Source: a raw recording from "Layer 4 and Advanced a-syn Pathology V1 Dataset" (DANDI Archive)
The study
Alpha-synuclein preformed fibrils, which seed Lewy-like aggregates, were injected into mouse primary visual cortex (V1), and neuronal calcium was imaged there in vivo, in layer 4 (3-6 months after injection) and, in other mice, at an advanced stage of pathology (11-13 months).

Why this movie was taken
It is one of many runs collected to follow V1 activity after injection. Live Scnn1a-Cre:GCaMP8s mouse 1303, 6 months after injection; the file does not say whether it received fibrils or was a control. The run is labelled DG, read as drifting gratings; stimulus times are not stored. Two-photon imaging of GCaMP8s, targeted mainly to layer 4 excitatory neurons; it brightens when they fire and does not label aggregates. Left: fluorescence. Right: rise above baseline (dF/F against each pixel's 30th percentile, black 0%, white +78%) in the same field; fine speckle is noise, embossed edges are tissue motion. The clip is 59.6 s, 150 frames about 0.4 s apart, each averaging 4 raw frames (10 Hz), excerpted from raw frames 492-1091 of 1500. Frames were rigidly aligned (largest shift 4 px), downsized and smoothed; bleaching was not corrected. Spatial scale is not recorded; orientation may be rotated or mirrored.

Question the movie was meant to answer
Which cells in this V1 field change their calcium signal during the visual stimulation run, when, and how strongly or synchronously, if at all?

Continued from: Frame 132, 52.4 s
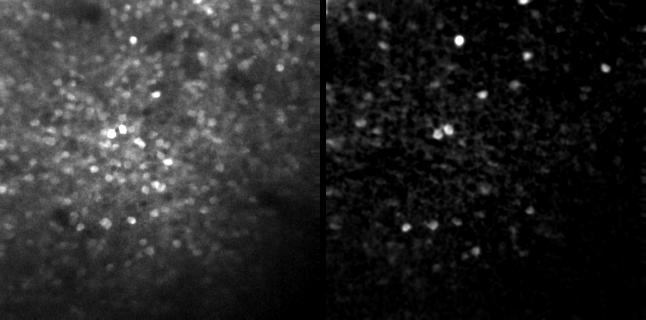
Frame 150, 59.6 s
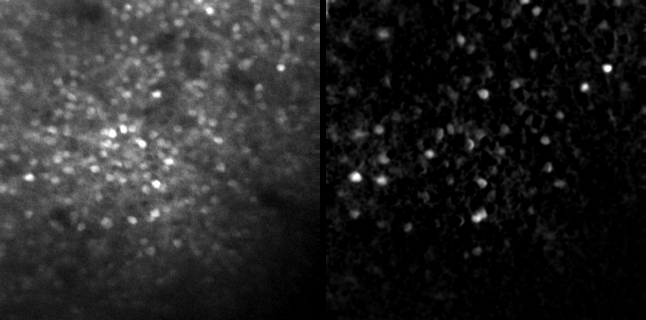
Layer 4 firing stays sparse to the end of the clip, with several neurons firing again rather than only new cells being recruited. The two adjacent cluster cells are strongest together at 52.8 to 53.6 s and decline in parallel from 54.0 s, both still partly raised at 55.2 s, an exception to the usual rule here that shared onset does not fix duration, so common input or coupling is plausible. One of them brightens again at 57.2 s more than the other. The strong upper neuron weakens from 54.4 s but stays moderately raised for several seconds, so its spiking slows rather than stopping.

A left-edge neuron is strong at 54.8 to 55.2 s, fades by 56.8 s, then rises from 58.0 s to be one of the two strongest at 58.4 s, a second rise that needs renewed spiking. An upper-right neuron weakens, then rebounds strongly from 56.8 s. These repeats could reflect returning preferred stimuli or spontaneous bursts.

The haze falls about 7% below baseline at 56.0 s while active somata persist. Crescents and a loss of sharpness at 59.6 s make weak cluster rises doubtful. Across the clip, small staggered groups respond without a clear field-wide somatic volley, but neither grating tuning nor a synuclein effect can be inferred.

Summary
Layer 4 excitatory neurons receive thalamic visual input, amplify it recurrently and are held sparse by inhibition. GCaMP8s reports their spiking as calcium rises that decay once firing slows. Throughout this minute, small changing sets of neurons were active while most somata stayed near baseline: on average about 3%, and never more than about 8%, of some 380 measured somata stood over 30% above baseline at once. Activity was widest at 0 to 1.2 s, 4.4 to 5.2 s and 8.8 s. Recruitment passed through the central cluster (8.8 to 10.0 s), a scattered set (16.0 to 17.2 s), the left-hand group (from 19.6 s) and the upper field (23.2 to 24.4 s). Three upper-edge neurons jumped together at 31.6 s, but only one remained strong at 34.8 s. Lulls came near 3.6, 11.2 to 12.4, 19.2, 36.0 and 38.4 s. Later, some upper neurons stayed raised for seconds (47 to 54 s), and others fired again (54.8 to 59.6 s). The shared haze rose and fell with the number of active somata, while quiet somata mostly stayed sharp, so it probably includes real neuropil and out-of-focus activity.

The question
Partly answered. The movie shows which cells changed and roughly when: scattered neurons, with different sets at 0.0, 8.4, 21.6, 32.0 and 59.6 s. The strongest somata approach or reach the +78% display ceiling, so their true peaks may be higher; many others rise weakly. Somatic synchrony is local and brief, clearest in the upper-edge group at 31.6 s and the adjacent cluster pair at 52.4 to 55.2 s, and no clear field-wide somatic volley appears. The shared haze is the only field-wide change, from about 15% below to 22% above baseline; it rises with somatic activity and is sometimes regional, so added light or simple defocus explains it poorly, though a gain change is not excluded. Weak rises are uncertain when the tissue moves (7.2, 38.4 to 39.2, 59.6 s). A spontaneous run from the same mouse a month earlier shows similar sparse turnover and similar haze swings, so neither needs a grating. Without stimulus times, no response can be assigned to a grating, and without treatment identity, none to synuclein.

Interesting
1. Neurons recruited together often stopped separately (4.0 to 6.4 s, 31.6 to 34.8 s). Common drive may start firing while tuning, adaptation or inhibition sets its duration. I am fairly confident of the pattern, not the cause. Repeated trials with stimulus times, running and pupil records, and interneuron silencing could test it.

2. Some neurons stayed raised for seconds or rose again, such as the lower-right cell at 14.0 and 16.4 s and the left-edge neuron at 54.8 and 58.4 s. Sustained or renewed spiking is likely; returning preferred stimuli, spontaneous bursts or altered excitability could underlie it. In a striatal-seeding mouse model, somatosensory neurons responded more strongly to whisking (PMC8643497), but nothing here tests that. Raw 10 Hz traces, simultaneous cell-attached recording and known fibril and control mice would help.

3. Many resting-bright cluster neurons changed little, yet an adjacent pair responded together at 52.4 s. High indicator level, raised resting calcium or steady firing could explain the brightness. The contrast is moderately certain, but a bright baseline also reduces dF/F. A calcium-insensitive co-label or lifetime imaging could separate these, and post-hoc phospho-synuclein staining could test a link to aggregates.

